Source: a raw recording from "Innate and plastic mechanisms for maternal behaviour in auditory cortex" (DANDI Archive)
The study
Isolated mouse pups emit ultrasonic distress calls, and virgin females can learn to retrieve them while co-housed with a mother and litter. The authors imaged calcium in excitatory or inhibitory neurons of female auditory cortex during tones, pup calls and altered calls, to ask how much of the cortex's sensitivity to pup calls is innate and how experience and oxytocin shape it.

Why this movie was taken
It is a baseline recording from a pup-naive virgin (C57BL/6), before co-housing. NV60 was later co-housed during playback of slowed calls and imaged again. Pitch-shifted versions of a pup call were played; the session name suggests prototypical call 71b shifted by 3, 6 and 9 semitones (our reading). Sound times are not stored. In vivo two-photon imaging of a calcium indicator (type not recorded) in excitatory neurons; a cell brightens as calcium rises with firing. One grey panel, about 0.26 s per frame, 230 frames, 0 to 58.62 s, cut from raw frames 683-916 of 980, so time 0 is not the recording's start. A 5-frame (1.3 s) running mean and slight smoothing blur brief events; flickering grain is photon noise. No motion or bleaching correction; fixed contrast, gamma 0.85; scale unknown; the picture may be rotated or mirrored.

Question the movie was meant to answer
Do excitatory neurons in a pup-naive female's auditory cortex change brightness while pitch-shifted pup calls are played, and if so which cells, when and how often?

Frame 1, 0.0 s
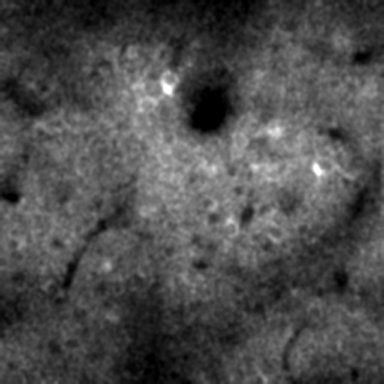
This is a patch of auditory cortex in a living mouse, where excitatory neurons, probably layer 2/3 pyramidal cells, carry a calcium indicator. When such a neuron fires, voltage-gated channels admit calcium and the indicator brightens within a fraction of a second, then fades over roughly a second as pumps and buffers clear the ion. Several somata appear as thin rings around dim nuclei, as expected when the indicator stays in the cytoplasm. The diffuse glow between them is neuropil, the mingled dendrites and axons of many cells. Blood vessels carry no indicator, so a large vessel, probably a penetrating one, forms a round void and capillaries form dark curved tracks.

Thalamic and intracortical inputs normally drive only a sparse subset of these neurons for any one sound. The experiment asks which cells respond to pitch-shifted pup calls before this virgin has lived with pups.

At this moment most somata barely stand out from the neuropil, consistent with low firing. One ring-shaped cell beside the large vessel has an intense patch at its edge, and a compact bright body lies across the field. Either could be active, or just rich in indicator or chronically calcium-loaded; only change over time will tell.

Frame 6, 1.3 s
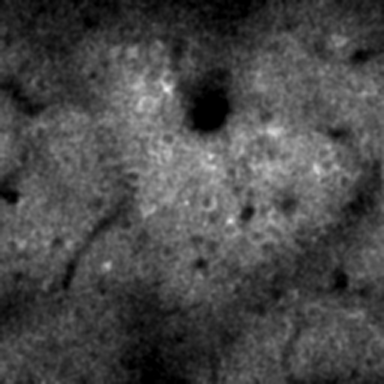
Several neurons and processes clear calcium together as the clip opens, so they were probably active just before it began. The ring-shaped cell beside the large vessel loses brightness in its soma and in the patch at its edge, and the compact body across the field, near the curved vessel, fades with it. A smaller compact body in the dark zone far from the vessel also dims, and the surrounding neuropil falls by about 6%. All do so within one to two seconds, about as fast as pumps and buffers clear calcium once spiking stops.

Depth movement could dim them too, but the capillaries and voids keep their course and, within photon noise, their contrast, so no such shift is needed. Apparent sharpening of faint rings near the compact body is no larger than that noise.

Only the decay is seen, so neither the strength of this activity nor its cause can be judged. Its spread over separate cells and neuropil would suit a shared event, possibly a call, rather than one cell firing alone.

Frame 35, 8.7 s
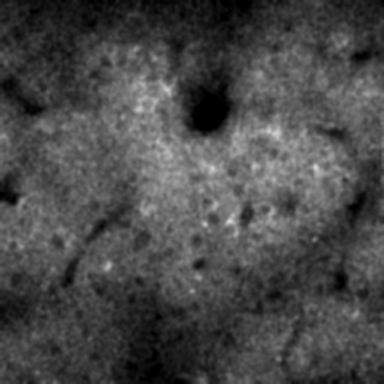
One excitatory neuron most likely fires a burst here, giving the first complete calcium rise and fall of the movie. Its soma, about two cell diameters from the steady compact body beside the long curved capillary, is lost in the neuropil until 3.8 s, stands out as a bright ring at 5.1 s, is faint by 6.1 s and has almost gone by 7.4 s. A fast calcium rise followed by clearance over a second or two would produce this, although the running mean blurs the onset. The tissue shifts sideways by a fraction of a cell diameter near 5 s, far too little to create such a cell, and no neighbour or capillary changes nearly as much.

The compact body beside the capillary changes little in comparison, which favours steady indicator or calcium load over a burst. Neuropil stays level, so this neuron fires without a population response. One responder among many quiet neurons fits sparse cortical firing; without sound times, it could be call-evoked or spontaneous.

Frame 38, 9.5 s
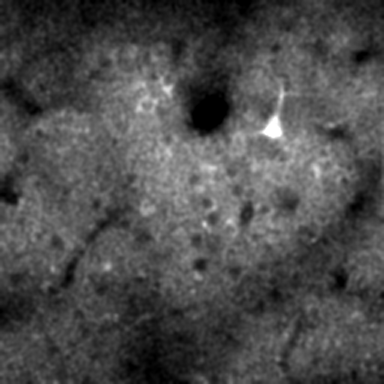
A pyramidal neuron almost certainly fires a strong burst here, and calcium rises along its main dendrite as well as in its soma. The cell lies across the large vessel from the ring-shaped cells. It is only a faint patch at 8.7 s, shows its soma at 9.0 s, and by 9.5 s has become a saturated triangle with a tapering process, probably its apical dendrite. In pyramidal neurons, spikes travelling back into the dendrites open voltage-gated calcium channels there, which would explain why both light up together. The running mean stretches the rise, so the true onset was probably more abrupt.

The vessels and voids hold their shape and contrast, so a depth shift revealing an already loaded cell is unlikely; a subsequent decay would confirm it. No neighbouring soma joins in yet, but the neuropil has begun to brighten by 9.5 s, as do a small compact body and the start of a curved fibre in the dark zone far from the vessel. Other axons and dendrites are therefore probably becoming active too. Whether a call drives this is unknown.

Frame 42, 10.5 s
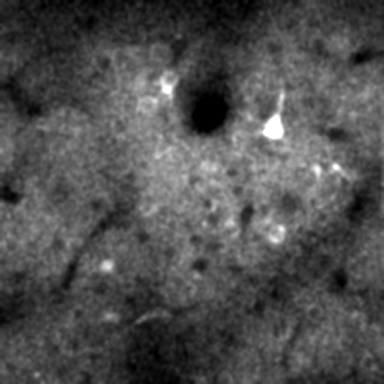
The cortex now shows a shared response, with several neurons and much of the neuropil gaining calcium within about a second of the pyramidal neuron. The pyramidal soma stays saturated, so it probably kept firing or took up more calcium than its pumps have yet cleared. The patch on the ring-shaped cell beside the large vessel reaches about half its rise by 9.7 s and its soma follows by 9.8 s. A small compact body and a curved fibre in the dark zone brighten from about 9.5 s, a ring-shaped soma beyond the small elongated void emerges from 10.2 s, and a compact body beside the long curved capillary brightens at 10.5 s. Across the field the neuropil peaks about 8% above its level at 8.4 s.

The vessels and voids change no more than photon noise allows, so calcium entry explains this better than a depth shift, though a small brief one cannot be excluded. The curved fibre is a labelled process, so its brightening is probably activity too. The pyramidal dendrite dims by 10.5 s while its soma stays saturated, as expected if calcium clears faster from a thin process. A common input, possibly a call, is the simplest cause.

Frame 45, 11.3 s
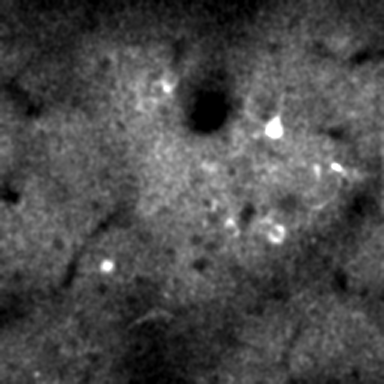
The response spreads to further cells while the first ones still hold their calcium. A ring-shaped soma beyond the small elongated void strengthens to its peak at 11.3 s, a second ring emerges on the void's other side, and the compact body by the long capillary becomes intense. A tapering process near the curved vessel, probably a dendrite, lights up over the same second, and a faint neurite between the pyramidal neuron and the large vessel grows clearer. The neuropil meanwhile falls back quickly from its peak, so these cells reach their peak after the field-wide rise has passed.

The pyramidal soma remains saturated, though less of it, and its main dendrite fades almost to nothing. That suits faster clearance from a thin process after spiking slows. The ring-shaped cell beside the large vessel and its patch begin to dim as well.

Vessels keep their contrast, so a focal shift is not needed to explain which structures brighten and which fade. Recurrent excitation or different preferred parts of a sound could stagger the cells in this way, but both are guesses.

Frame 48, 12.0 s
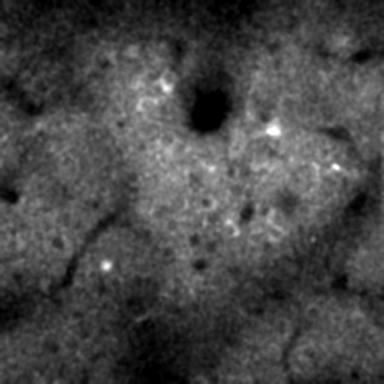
The responding neurons now clear their calcium together, completing the rise and decay expected of firing. The pyramidal soma shrinks and dims steadily from 11.3 s and reaches half its rise at about 12.0 s, and this decay supports the burst read at 9.5 s. The ring-shaped soma beyond the small elongated void drops at much the same time, as do the ring-shaped cell beside the large vessel, the compact body by the long capillary and the tapering process near the curved vessel. Pumps and buffers removing calcium after spiking stops would produce this over about a second.

The neuropil has already dropped slightly below its level before the response. That could reflect a brief lull in local input, perhaps from inhibition recruited by the response, but nothing here tests it.

Vessels stay as visible as before within the noise, so a shared loss of focus is an unlikely cause. Several cells rising within about two seconds and falling together is more than isolated single-cell firing; it looks like one population event.

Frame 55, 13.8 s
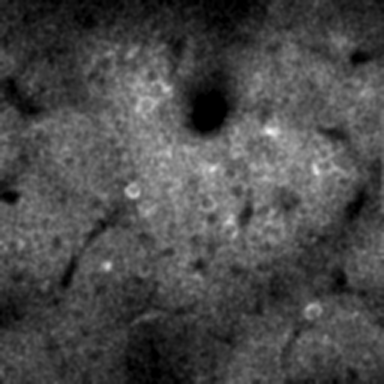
Two excitatory neurons probably fire in turn, about a second apart, after the population event has ended. The first, beside the short capillary beyond the large dark band, is indistinct at 12.0 s, appears as a faint ring at 12.5 s, is bright by 13.3 s and starts to soften at 13.8 s. The second, near the inner end of the long curved capillary, is barely traceable at 13.6 s and stands out at 13.8 s. Both show a lit cytoplasm around a dark nucleus, and the capillaries beside them do not change, so calcium entry is the likely cause. Their staggered rises and the quiet neuropil suggest separate drives rather than one shared volley. They come four to five seconds after the pyramidal neuron's burst, so they may be spontaneous, or late or delayed responses to a sound; without sound times this cannot be settled.

The pyramidal neuron and the compact body by the long capillary keep fading towards their earlier levels, the slow tail of clearance after their bursts. The ring-shaped cell beside the large vessel is also back near rest.

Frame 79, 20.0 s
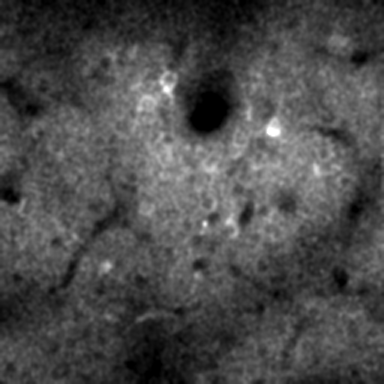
Excitatory neurons keep firing one after another, and then a second population response begins about 10 s after the first. The neuron beside the short capillary is gone by 14.8 s. The one at the inner end of the long curved capillary peaks about then and disappears by 15.9 s. A third soma, between the pyramidal neuron and the small elongated void, is intense at 15.9 s, dimmer at 16.9 s and lost by 17.9 s, as expected of a calcium transient from a short burst. A spot much smaller than a soma lights beside a small void at 17.9 s and fades over the next two seconds; it is probably a neurite in cross-section.

From about 19.7 s the pyramidal neuron, the patch on the ring-shaped cell and the small compact body in the dark zone brighten together, and the neuropil begins to rise. The same set rose together between 9 and 10 s. With vessels unchanged, co-firing explains this better than a returning focal plane. A shared drive that recurs after about 10 s, perhaps a repeated sound, is therefore possible, though two cycles prove little.

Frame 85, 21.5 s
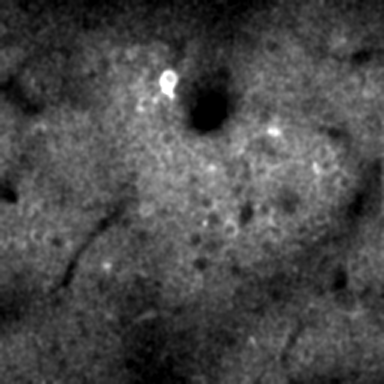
The ring-shaped excitatory neuron beside the large vessel very probably fires a strong burst, the most convincing response so far. Its cytoplasm is already traceable around the nucleus at 20.0 s, then climbs to saturation by about 20.7 s and stays there through 21.5 s. The patch at its edge merges with the soma into a tapering stub, so it is probably the base of a dendrite where calcium rises too. The adjoining ring barely changes and the vessel keeps its place, so calcium entry explains this better than focus. The plateau suggests continued spiking or slow clearance, though saturation hides any modest fall.

The pyramidal neuron across the vessel peaks first, at 20.2-20.7 s, with its dendrite faintly lit, and has fallen about halfway by 21.5 s. The ring-shaped cell's rise trails it by roughly half a second, as it did near 10 s. The neuropil and the small compact body in the dark zone also peak about 20.5 s and fall again. This is therefore a second shared response, in which the ring-shaped cell fires harder and the pyramidal neuron more weakly than before. A different sound on each presentation could cause that, but so could trial-to-trial variability.

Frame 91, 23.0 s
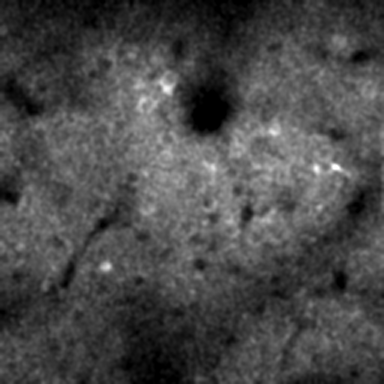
The ring-shaped neuron beside the large vessel now clears its calcium, completing the rise, plateau and decay expected of a real burst. Its soma drops out of saturation from 21.8-22.0 s and is only a faint ring by 23.0 s, a fall over about a second that suits pumps and buffers removing calcium once spiking stops. The adjoining ring stays as visible as before, and the nearby voids hold their contrast, so focus loss is unlikely. The patch at the dendrite base outlasts the soma; since it was bright before this burst, it probably has a high resting signal.

As this cell falls silent, a slender tapering process near the curved vessel lights up at 22.8-23.0 s. It is the one that joined the response near 11 s and is probably a dendrite filling with calcium. It now rises while the pyramidal and ring-shaped cells are falling and the neuropil is low, so this time it is active on its own schedule rather than as part of the shared response.

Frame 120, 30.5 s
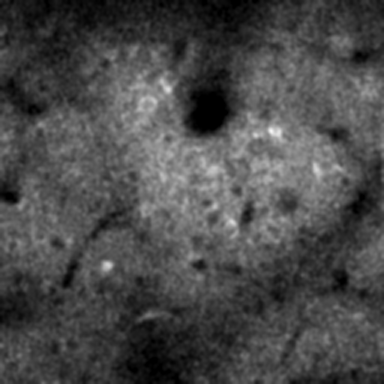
Separate neurons and processes fire in turn over these seven seconds, and the pyramidal neuron gives only a weak rise near the end. A soma between it and the small elongated void is lost in the neuropil at 24.3 s, bright at 25.6 s, a dimmer patch at 26.6 s and almost gone by 27.9 s. It lies where the neuron active at 15.9 s did, so this is probably a second burst from one cell, about 10 s later and, as before, some six seconds after a shared response began.

The tapering process near the curved vessel stays intense to 24.3 s and fades by 25.6 s, a dendritic calcium transient that completes its decay. The compact body by the long capillary brightens sharply between about 27 and 28 s, when it is nearly as intense as near 11.5 s, and dims by 29.9 s. Because it returns to a lower level each time while the capillary beside it is unchanged, it is probably an active cell or process rather than a steady bright object.

The pyramidal neuron rises modestly at 29-30 s, about 10 s after its last response, and the dendritic patch beside the large vessel starts to rise at 30.5 s. A weak third round of the shared response may be starting. Vessels hold steady, so returning depth is not needed.

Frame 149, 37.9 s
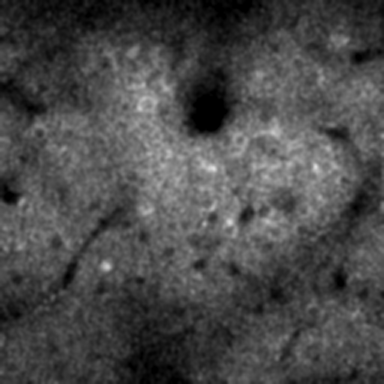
The ring-shaped neuron beside the large vessel probably fires again at about 31 s, more weakly, on the 10 s spacing of its earlier responses. Its dendritic patch intensifies into a short curved process by 31.7 s and is back near its earlier level by about 33 s, and the soma itself brightens by roughly a third of its rise near 21 s. The small compact body in the dark zone and the neurite between the large vessel and the pyramidal neuron rise with it, again less than before. The adjoining ring and the vessels hold steady, so calcium entry fits better than focus. The pyramidal neuron's modest rise just before this completes the usual order, but the neuropil shows no clear increase, so this round recruits little of the network.

The compact body beside the long capillary is subdued until 33.0 s, intense from 34.3 to 36.6 s, then dimmer. With the capillary unchanged, this is probably another burst of its own, unrelated to the shared response.

After 33 s the pyramidal neuron is only a weak patch and no other soma convincingly brightens. The link between the recurring response and a call remains unproven.

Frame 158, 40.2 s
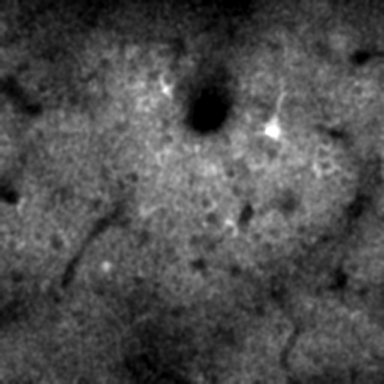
The pyramidal neuron across the large vessel probably fires another strong burst, about 30 s after the one near 9.5 s. Its soma is only a weak patch through 39.4 s, is intense by 39.9 s and saturated by 40.2 s, with calcium apparently rising along the same tapering dendrite, as expected if spikes spread back into it.

The dendritic patch across the vessel and the neuropil begin to rise over the last half second, and other ring-shaped cells stay near their earlier level. Capillaries and voids keep their contrast, so a depth shift cannot account for the steep change.

This burst falls about 10 s after the weak response near 30 s and about 20 s after the one near 20 s. Four rounds at that even spacing, with the pyramidal neuron leading when the response is strong, are hard to explain as chance overlap of spontaneous bursts. A regularly repeated sound is the simplest drive, though nothing in the movie marks when a sound was played.

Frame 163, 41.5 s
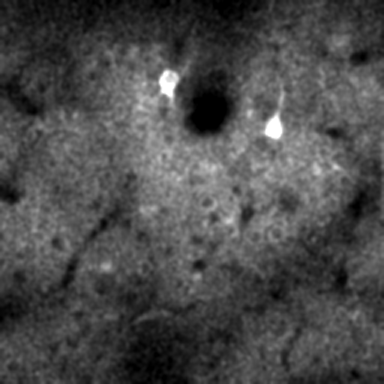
The ring-shaped neuron beside the large vessel very probably fires another strong burst, about 20 s after its strongest so far, while the pyramidal neuron across the vessel is still loaded with calcium. At 40.2 s only its dendritic patch stands out. The cytoplasm then brightens around the nucleus by 40.7 s and nears saturation by 41.5 s, and a faint process, probably another dendrite, extends from it. The pyramidal soma fills out to a saturated teardrop by 40.7 s and holds, so spiking probably continues or clearance lags.

The two cells are not alone. The neuropil rises about 8% to a peak near 40.7 s, and the small compact body, the curved fibre and the neurite between the vessel and the pyramidal neuron brighten within the same second. The pyramidal rise leads the ring-shaped cell's by roughly 0.8 s, as it did near 10 s, though clipping may make that lead look somewhat longer than it is.

The response therefore looks like a network event that recurs about every 10 s, in which these two neurons take part with fixed order and variable strength. A repeated call could drive it; a movement that a sound triggers could also contribute.

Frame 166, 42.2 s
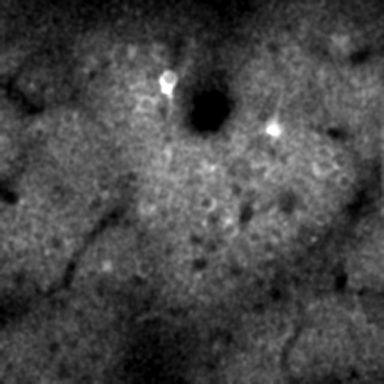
The pyramidal neuron starts to clear its calcium, ahead of the ring-shaped neuron that followed it. Its soma holds through 41.7 s, then shrinks by 42.0 s to a soft-edged spot still saturated at its core, and its dendrite fades almost completely, as expected if calcium leaves a thin process faster than a soma once spiking slows. The neuropil has already fallen from its peak to slightly below its level before the response, and the curved fibre, a labelled process that brightened with it, dims too. The same order, with neuropil and fibre fading before the pyramidal soma is clear, was seen near 12 s.

The vessels and voids keep their contrast throughout, so clearance explains the shared dimming better than a change of focal plane.

The ring-shaped neuron dims only slightly. Its cytoplasm stays bright around a clearer nucleus, and its dendrite base remains saturated, so its calcium probably stays high from continued firing or slow clearance. A process below the dendrite base becomes traceable, probably one of its dendrites. No new responder is convincing.

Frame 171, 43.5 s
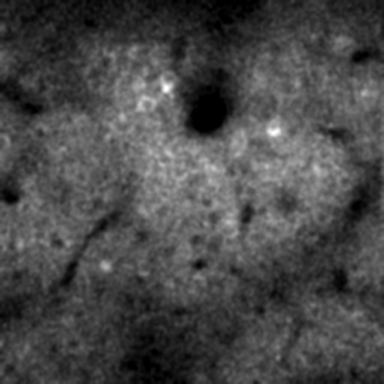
The ring-shaped neuron beside the large vessel now clears calcium from this burst, completing a rise and fall much like the one near 21-23 s. Its cytoplasm dims progressively from 42.5 s and is only a faint ring by 43.5 s, while the patch at its dendrite base shrinks but stays bright, as it did then. The adjoining ring persists, so pumps and buffers removing calcium after spiking slows explain this better than focus. With strong cycles about 20 s apart and weaker ones near 11 and 31 s, this is the best-supported repeat responder.

The pyramidal neuron dims to a small bright core and its remaining dendrite disappears, which is the same clearance in the cell that fired first. Both fall by half at about 42.7 s, although the pyramidal neuron rose earlier, so its calcium was held high for longer.

A faint oval ring between the pyramidal neuron and the vessel can be traced, but its brightness stays within the noise range it has shown throughout, so it is a quiet neighbour and not a new responder.

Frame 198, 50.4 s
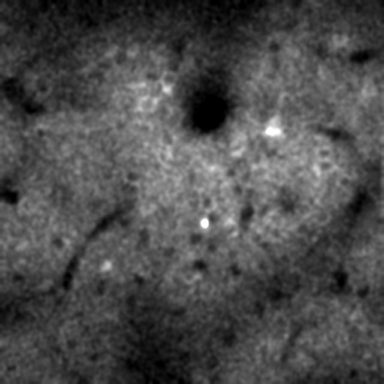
The pyramidal neuron across the large vessel probably fires again, after its calcium signal had returned to rest. Its soma fades to a weak patch by 47.1 s and stays weak through 49.1 s, then by 50.4 s is saturated, with the base of its dendrite lit. The nearby vessels hold, so calcium entry fits better than focus.

The neuron has now brightened near 9, 20, 29, 40 and 50 s, about every 10.2 s. An outside schedule explains such regularity better than spontaneous firing or chance movement, so repeated call playback is the likely drive, although its times are not recorded here.

Between responses the network is quiet, apart from the compact body by the long capillary, which brightens moderately between 47 and 49 s, off this schedule. A spot much smaller than a soma also becomes intense beside a small void from about 49.5 s, just as the new response begins. It is probably a neurite crossing the plane, at the place of the one seen at 17.9 s. The ring-shaped neuron has not yet risen: its dendritic patch has faded since 43.5 s and its soma is at rest.

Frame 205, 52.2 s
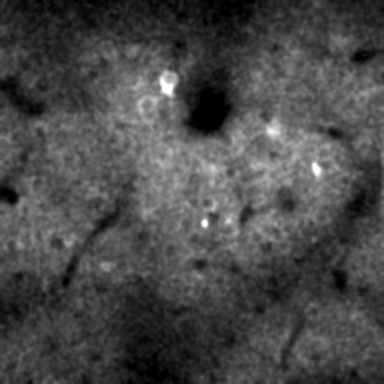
The ring-shaped neuron beside the large vessel very probably fires another strong burst, about 10 s after the last. At 50.4 s only its dendritic patch stands out; the cytoplasm then brightens around the nucleus from 50.7 s, nears saturation by 51.2 s and holds to 52.2 s, so spiking probably continues or clearance lags. The adjoining ring brightens little, so focus would not explain this.

As near 10, 20 and 40 s, the pyramidal neuron rises first and this cell follows, here by about 0.8 s. The pyramidal soma dims after 51.2 s to a soft patch as it clears calcium. The neuropil again peaks, about 6% up, near 51.2 s, and the small compact body in the dark zone rises with it. That repeated set and order suggest one recurring drive passing through the network.

A narrow body near the curved vessel appears at 50.9 s and saturates by 51.7 s. It is the compact body that was bright as the clip opened and rose again near 10.5 s, so it is probably a dendrite or small cell that joins only some responses. Vessels beside it do not change, so calcium entry is likelier than exposure by a depth shift.

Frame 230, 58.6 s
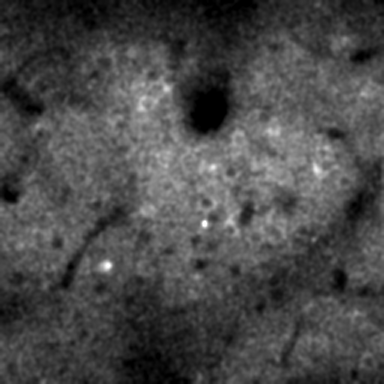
The ring-shaped neuron beside the large vessel clears this calcium load as it did the others: its soma leaves saturation by 53.2 s and is a faint outline by 54.3 s, while the adjoining ring persists. An excitatory neuron beside the short thick vessel on the far side of this pair probably fires briefly. Its cytoplasm stands out at 54.3 s, is brightest near 55.0 s and is almost lost by 56.6 s, while that vessel stays. It fires about five seconds after the shared response began, so it belongs with the scattered single bursts between responses.

The narrow body near the curved vessel fades by 54.3 s, returns with a fine process by 56.6-57.6 s, then dims as the compact body by the long capillary intensifies. Each has brightened separately before and the vessels beside them hold, so these are probably independent bursts. The small spot beside the void remains bright for more than eight seconds, far longer than its first event; sustained calcium or a lasting local change could explain it.

The pyramidal neuron stays weak, but on its 10 s spacing its next burst falls beyond this movie. Overall, a few neurons respond together at regular intervals, and others fire sparsely in between; no recorded sound time confirms what drives them.

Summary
Excitatory neurons in this auditory cortex brighten when firing admits calcium and dim as pumps and buffers clear it. Over 58.6 s most stayed near the neuropil level, but a small set responded together about every 10.2 s. The pyramidal neuron across the large vessel began to rise near 9, 20, 29 (weakly), 40 and 50 s. The ring-shaped neuron beside the vessel peaked near 10.8, 21.2, 31.2, 41.5 and 51.7 s, weakly in the first and third of these. A small compact body in the dark zone and a neurite near the vessel rose each time, and the neuropil rose clearly, by about 4-8%, near 10, 20, 41 and 51 s. The opening second shows the tail of an earlier round. Near 11 s further cells joined. Between rounds, other cells fired singly, near 5.4, 13.6, 14.6, 16 and 26 (one soma, probably twice) and 55 s, and a compact body by the long capillary brightened near 28, 35 and 48 s. The tissue moved sideways only by a fraction of a cell, and vessels and voids kept their contrast within photon noise, so no lasting depth shift is evident, though small brief ones cannot be excluded.

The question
The movie answers this largely. Some excitatory neurons change brightness repeatedly, and the clearest are the ring-shaped and pyramidal neurons, both saturated at 41.5 s; the ring-shaped soma is a faint ring at 23.0 s. Playback probably drives these changes. Sound times are absent, but in recordings from two other naive females hearing the same kind of calls, neuropil rises on the same 40-frame cycle counted from the start of the recording. A spontaneous rhythm would not be expected to share that schedule across animals. The scattered single bursts may be spontaneous. Mice also make small whole-body twitches to sounds [PMC13326863], so a sound-triggered movement could add to the response. The movie does not show which pitch any cell prefers or whether sensitivity is innate.

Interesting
First, the pyramidal neuron leads the ring-shaped neuron by about 0.4-0.8 s in all four strong rounds. Different response latencies or onward excitation could cause this. I am fairly confident of the order, less of the delay, because of the running mean and clipping. Faster imaging with sound onsets would test it.

Second, the rounds differ in strength and membership: the ring-shaped neuron is strongest near 21 s, when the pyramidal neuron is modest, and both are weak near 30 s. The pitch may change from one presentation to the next, or the brain state may vary. Matching every trial of the full recording to its pitch, with silent trials and body tracking, would decide.

Third, the neuropil rises with the shared response and then falls slightly below its earlier level. In visual cortex neuropil responds more reliably than nearby somata [PMC5519560], so it may report the common input, and the dip may reflect inhibition. The rise is clear; the cause of the dip is a guess that recording inhibitory neurons could test.

